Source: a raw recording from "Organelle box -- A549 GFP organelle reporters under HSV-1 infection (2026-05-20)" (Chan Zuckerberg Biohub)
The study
Live A549 human lung adenocarcinoma cells, each well carrying one GFP-tagged organelle marker, were left uninfected or given mCherry-tagged herpes simplex virus 1 (HSV-1) at MOI 3 and imaged on a spinning-disk confocal.

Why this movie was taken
It is one of 16 fields of infected well C3; 9 fields of uninfected well D3 are the control. The collection records several organelle markers with and without virus; nobody chose this field for what it shows. Top left: GFP-tagged COG8, a Golgi marker (maximum projection, which may not span the whole cell depth). Top right: label-free phase, one plane. Bottom left: the virus's mCherry, which fills infected cells, one plane. Bottom right: Hoechst (DNA), one plane. Eight frames, at 0, 3, 6, 9, 12, 15, 18 and 21 h after virus was added; 0.349 µm per pixel. Contrast is fixed, gamma 0.7, and the brightest parts can saturate. Bleaching, drift and focus are not corrected. Cells can move, divide or detach unseen between frames, and fields of one well may overlap and are not independent replicates.

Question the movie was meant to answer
Do the COG8 signal, viral mCherry, nuclei and cell shape change over 21 h after HSV-1 is added, and if so, when and in which cells?

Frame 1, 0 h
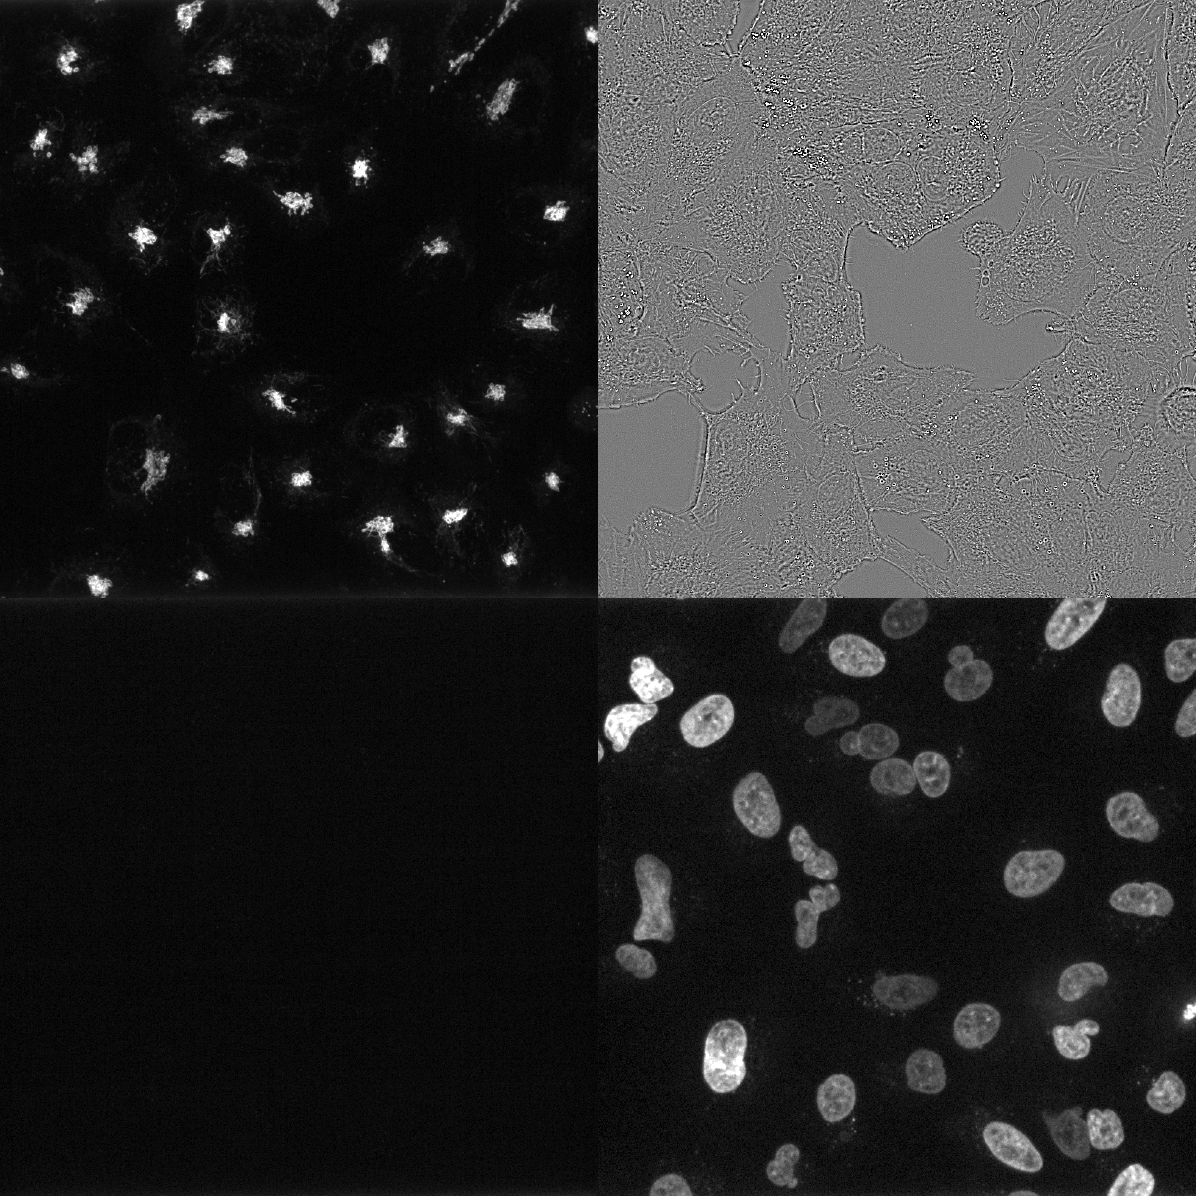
These A549 lung epithelial cells still look uninfected and have an intact secretory system. COG8 belongs to the COG complex, which tethers vesicles recycling enzymes between Golgi cisternae and so keeps the stack's glycosylation machinery in place. In most cells COG8 is concentrated in one compact, lobed cluster beside the nucleus, as expected for a Golgi ribbon gathered by microtubules and dynein near the centrosome. Faint strands radiate from several clusters, probably tubules or vesicles along microtubule tracks.

The cells are flat and spread in a nearly confluent sheet with a few open gaps. Their nuclei are mostly smooth ovals with textured chromatin, but several are lobed or paired with a smaller body before any viral effect could be expected, so such shapes alone will not signify infection. One rounded cell at the field's edge holds very bright, compact DNA and is either mitotic or dying.

Viral mCherry is undetectable, which fits virus only just added and reporter not yet made; it does not show which cells have taken up virus. At MOI 3, most cells should nominally receive an infectious particle. HSV-1 is known to replicate in the nucleus and acquire its final envelope from trans-Golgi or endosomal membranes, so the experiment asks whether and when Golgi, nuclei and cell shape change as mCherry appears.

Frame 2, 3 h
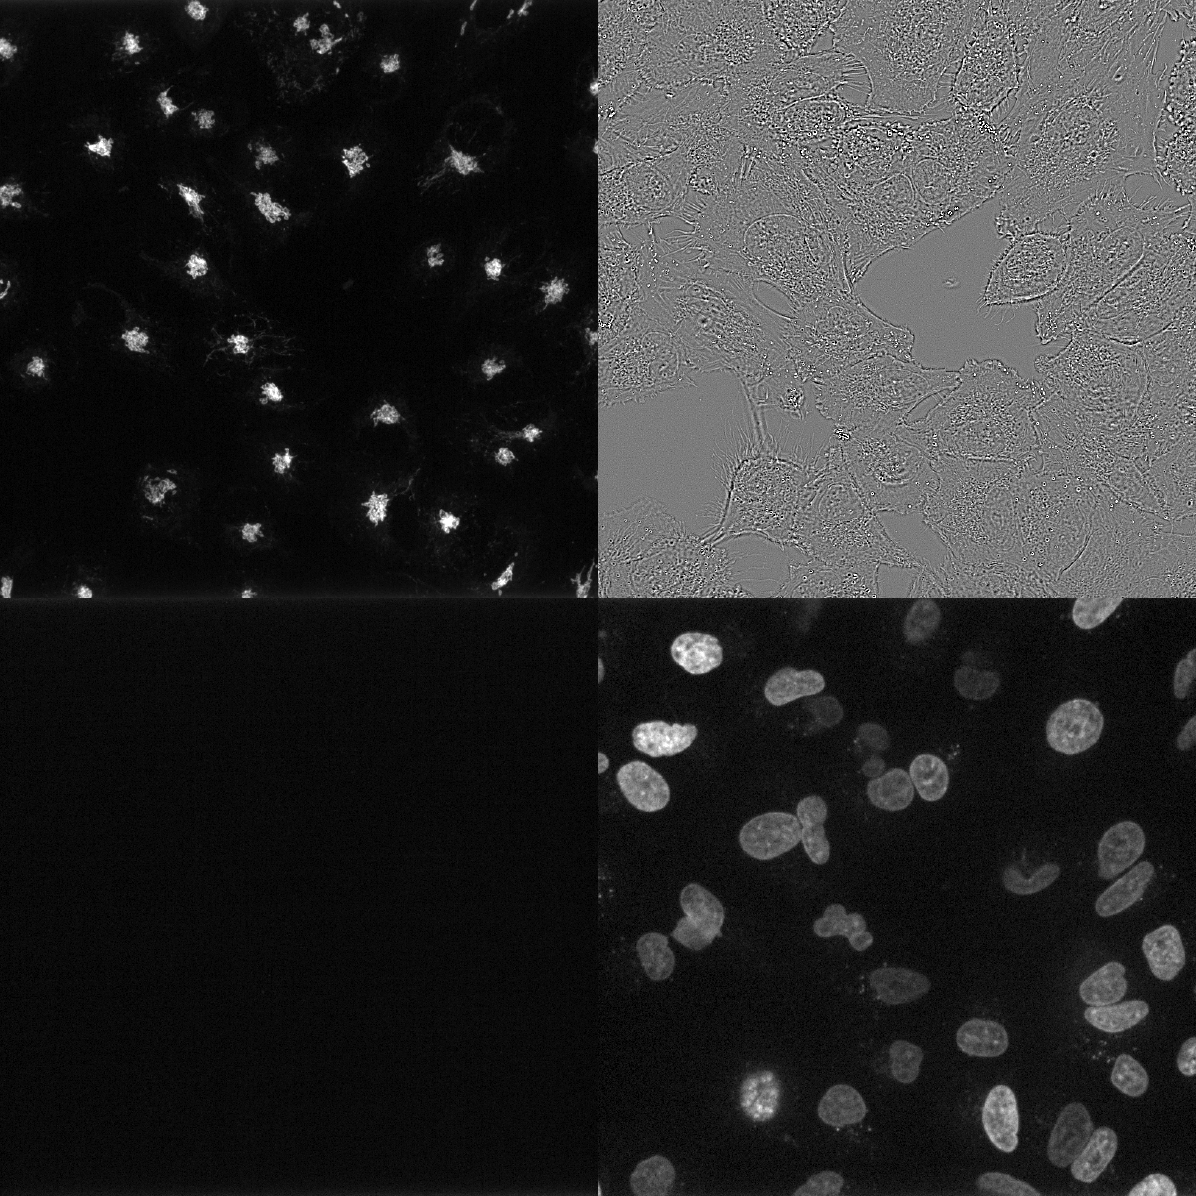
The cells are still migrating and remodelling normally, without a recognisable infection response. Viral mCherry remains undetectable at 3 h, so entry or early viral gene expression may be under way, but too little mature reporter has accumulated to show it. Most cells keep COG8 in one compact juxtanuclear cluster, so their Golgi ribbons have not broadly dispersed.

The clearest change is in the cell beside the left-hand gap. Its chromatin, among the brightest at 0 h, has become coarse and granular, COG8 has separated into lumps, and the body has pulled in, leaving retraction fibres. Together these suggest entry into mitosis, when Golgi ribbons are known to unlink; early cell death or a viral effect remains possible.

A cell bordering the central gap has also contracted, and its nucleus now appears as a dim crescent around its COG8 cluster, although one Hoechst plane may miss part of it. A cell at the top edge has scattered COG8 fragments, but most of its Golgi was out of view at 0 h, so that is not a dated change.

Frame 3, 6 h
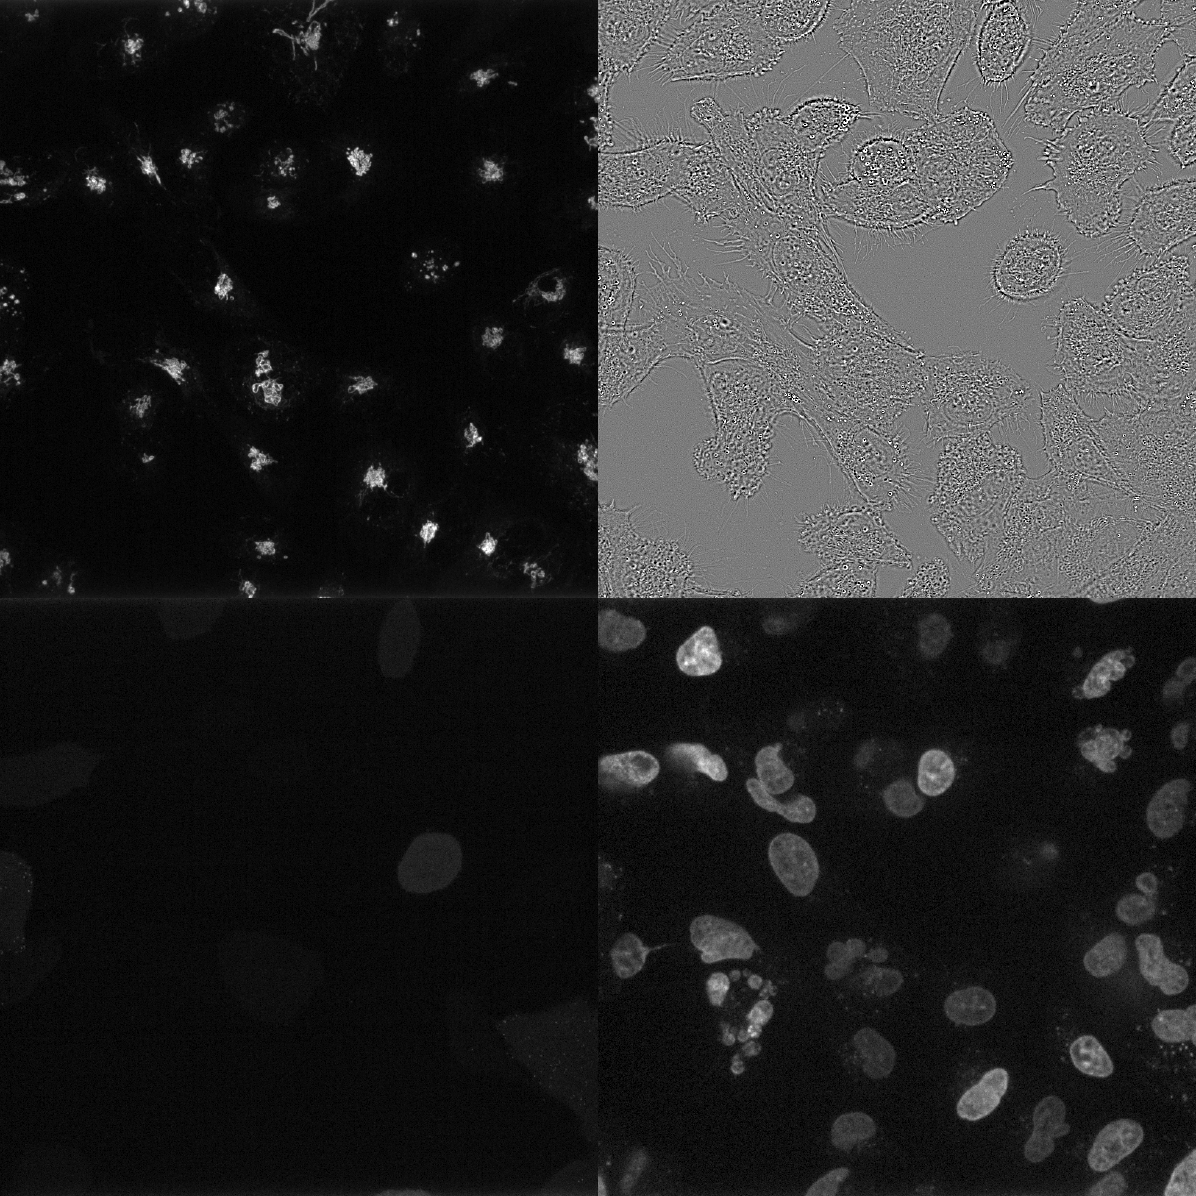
Viral gene expression has crossed the detection limit: faint mCherry fills a minority of cells, so reporter protein built up between 3 and 6 h, unevenly from cell to cell. The brightest is the rounded cell in the central gap, probably the one already contracted at 3 h, whose contraction may therefore have been an early viral effect. Its COG8 has broken from one cluster into separate puncta, and its nucleus is barely visible, probably lifted out of the Hoechst plane. A fainter mCherry-positive cell across the gap has swollen, looped COG8, so Golgi disruption appears early but is not uniform; many cells keep compact clusters.

Infection is probably already acting below detection. Cells across the sheet have retracted, including cells without detectable mCherry, and even compact Golgi are dimmer: total COG8 signal is about 40% below 0 h. Over the same hours uninfected cells closed their gaps and lost at most 16%. Viral shutoff of host protein synthesis may contribute; in fibroblasts it removes about 30% of host mRNA per hour and reduces adhesion proteins by 8 h (PMC7925104).

The possible mitotic cell by the left gap is now elongated with many separate DNA bodies. Failed mitosis with micronucleation probably fits better than apoptosis, because the cell remains spread; it shows no clear mCherry. Two other mCherry-negative cells, where nuclei were smooth ovals at 3 h, now have budded nuclei beside compact COG8.

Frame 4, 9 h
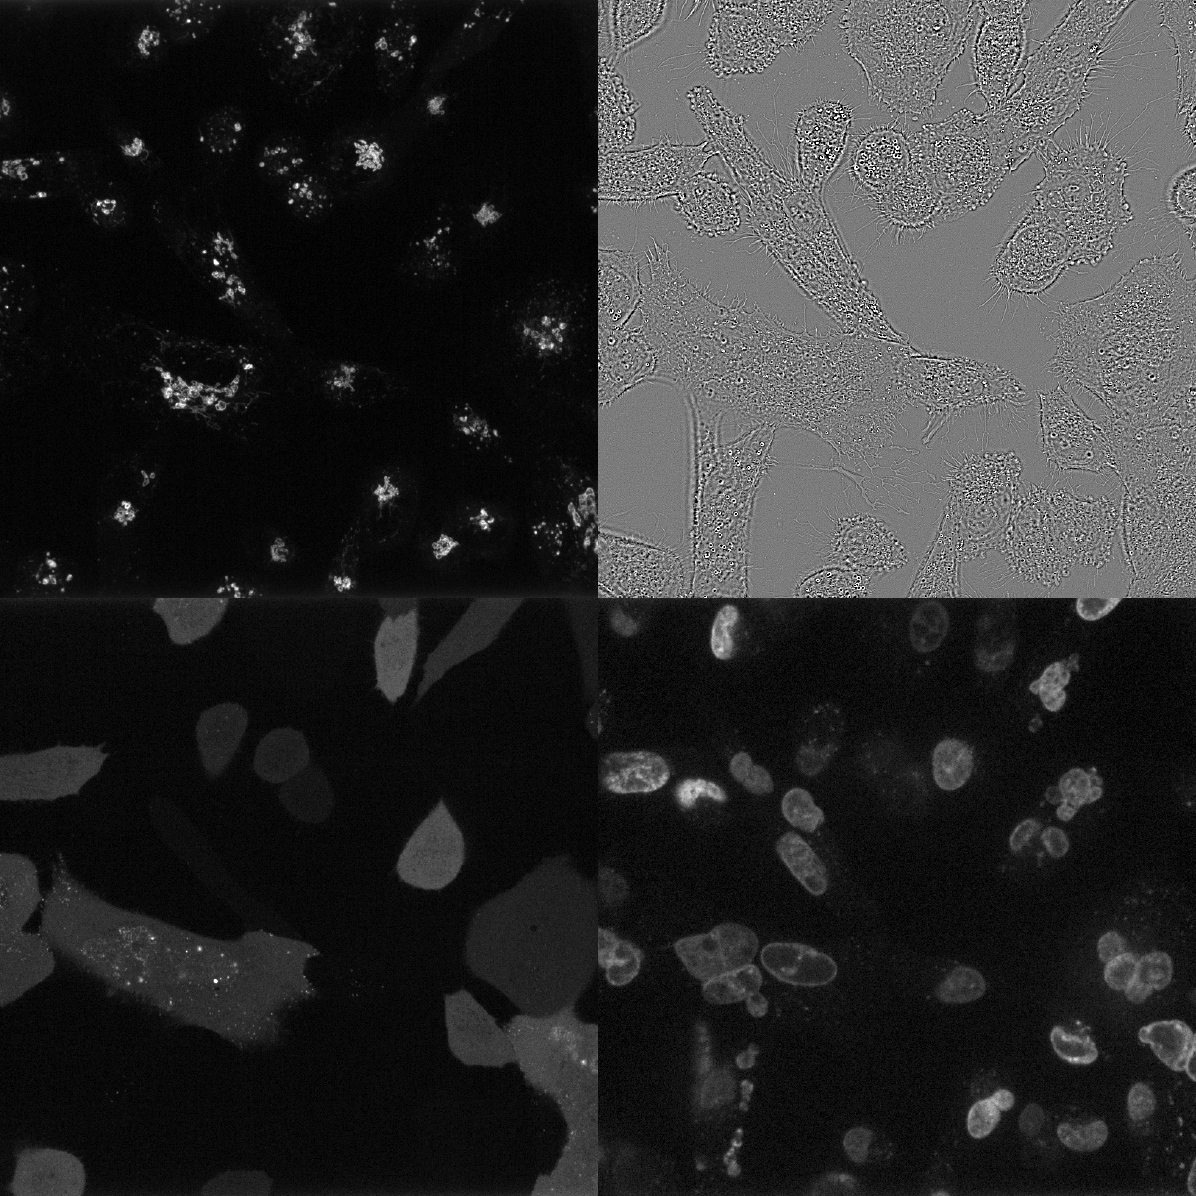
Infection has moved into an overt replication phase: viral mCherry is brighter and in many more cells, and it now tracks with Golgi disruption. COG8 is scattered or lumpy in most mCherry-positive cells, including the long, faintly positive cell that was compact at 6 h, while several negative neighbours keep tight clusters.

Some infected nuclei now hold Hoechst as a thin rim around a dark interior. This fits viral replication compartments, known to expand in HSV-1 infection and push host chromatin to the nuclear edge.

Left of centre, a broad mCherry-filled area encloses several crowded nuclei, and formerly separate COG8 clusters have become a ragged arc beside them. Cell–cell fusion probably explains this, driven by viral glycoproteins at the surface. A dimmer area with four clustered nuclei at the right may be another syncytium.

The central-gap cell remains alive-looking, is now teardrop-shaped and touches a neighbour. The micronucleated cell is still spread and mCherry-negative, so its defect still cannot be tied to infection.

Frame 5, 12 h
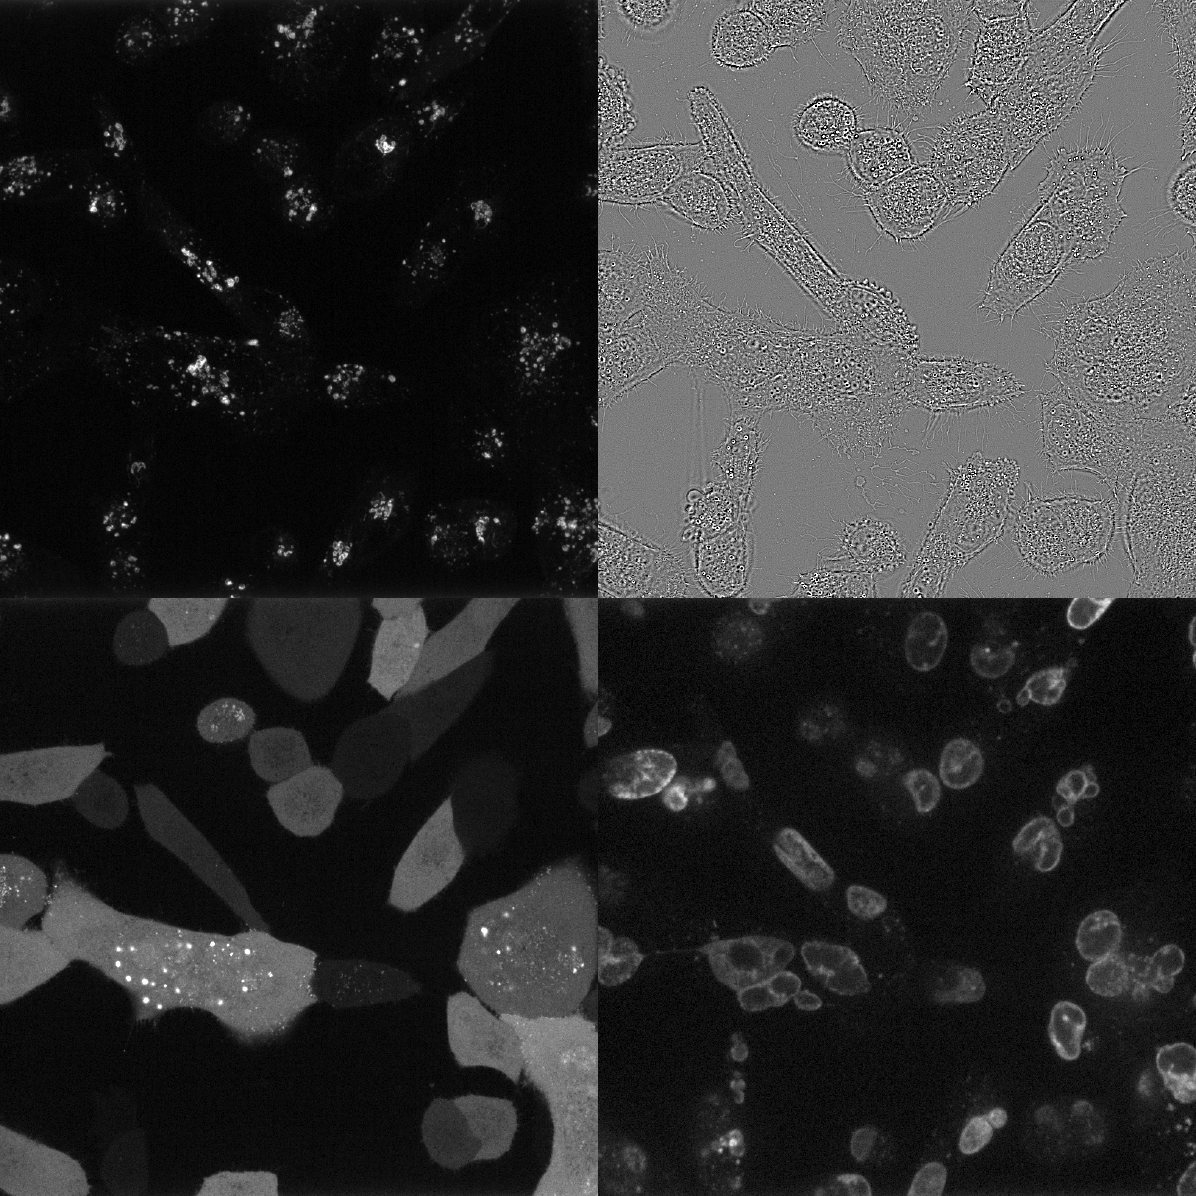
Infection now reaches most cells in view, and Golgi breakup has become the general state. mCherry has risen in cells already positive and appeared in many that were negative, at different rates: the lower cell of the touching pair above centre has overtaken its partner. Several Golgi that were compact at 9 h, including that of the cell at the left syncytium's tip, are now scattered COG8 puncta in faintly positive cells. Their earlier negativity therefore probably reflected delayed expression rather than escape. An elongated lower cell without clear mCherry has loosened too, so fragmentation may precede detectable reporter or have another cause.

The left syncytium's COG8 arc has broken into a clump and dispersed puncta. Bright mCherry bodies inside it and the right-hand multinucleated area may be reporter accumulating in lysosomes or autophagic compartments; viral assemblies are possible. More nuclei show peripheral Hoechst rims, consistent with expanding replication compartments.

The micronucleated material now lies in at least three bodies: an upper strip with a chain of micronuclei and no mCherry, a blebbing rounded body with a trace of it, and a lower one with clumped DNA and clear mCherry. Their unequal mCherry suggests separate cells, perhaps daughters of the faulty division, although a neighbour may have moved in.

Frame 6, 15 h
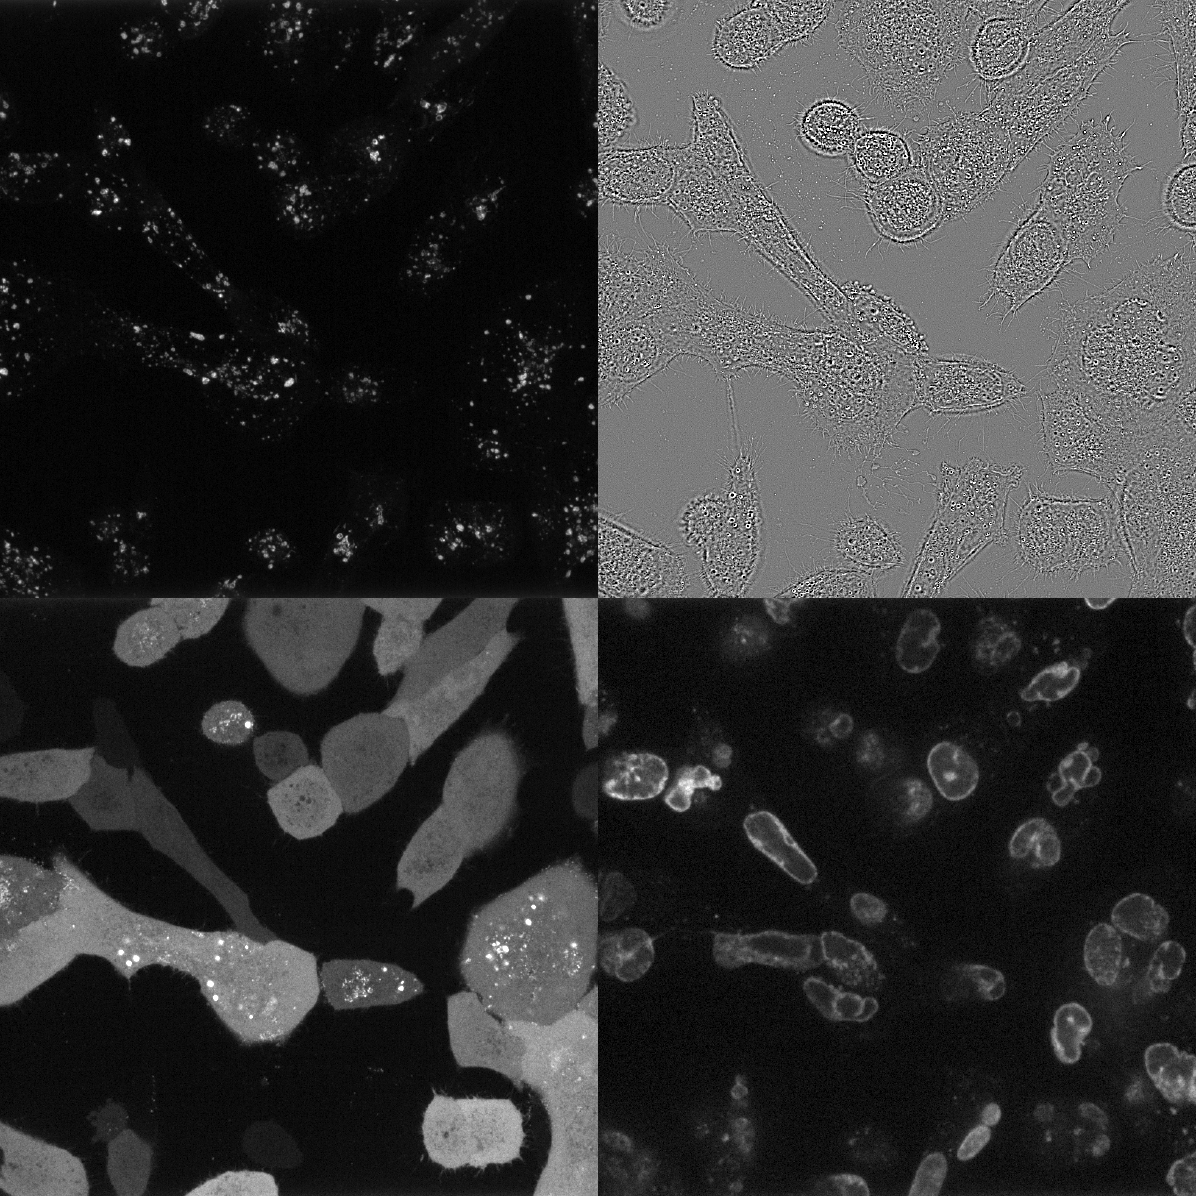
Viral expression is catching up in cells that switched on late, so some neighbours now match. In the right-of-centre pair, the dim cell's mCherry has risen more than tenfold and equals that of its partner, which has stayed level. Because the brighter cell lost none, the dim cell's own synthesis explains the match better than cytoplasmic mixing. The lower-right pair, clearly unequal at 12 h, is now uniform with no visible boundary, and brighter than either cell was. Fusion there is possible, but synthesis must have added to it and coincident levels could hide a boundary.

The tapered cell beside the left syncytium remains distinct, and so does the cell at the syncytium's tip, which has gained its own mCherry and bright internal bodies.

Golgi breakup has deepened: the syncytium's COG8 clump has spread into puncta, and the tapered cell carries puncta along its length. In a small lower cell, COG8 has scattered as faint mCherry appeared, so the two changes fall in the same interval; an elongated neighbour is still negative despite its loosened Golgi. Of the bodies with fragmented DNA, the lower one is now clearly mCherry-positive and the blebbing one less so, while the strip of micronuclei is barely above background; all remain attached.

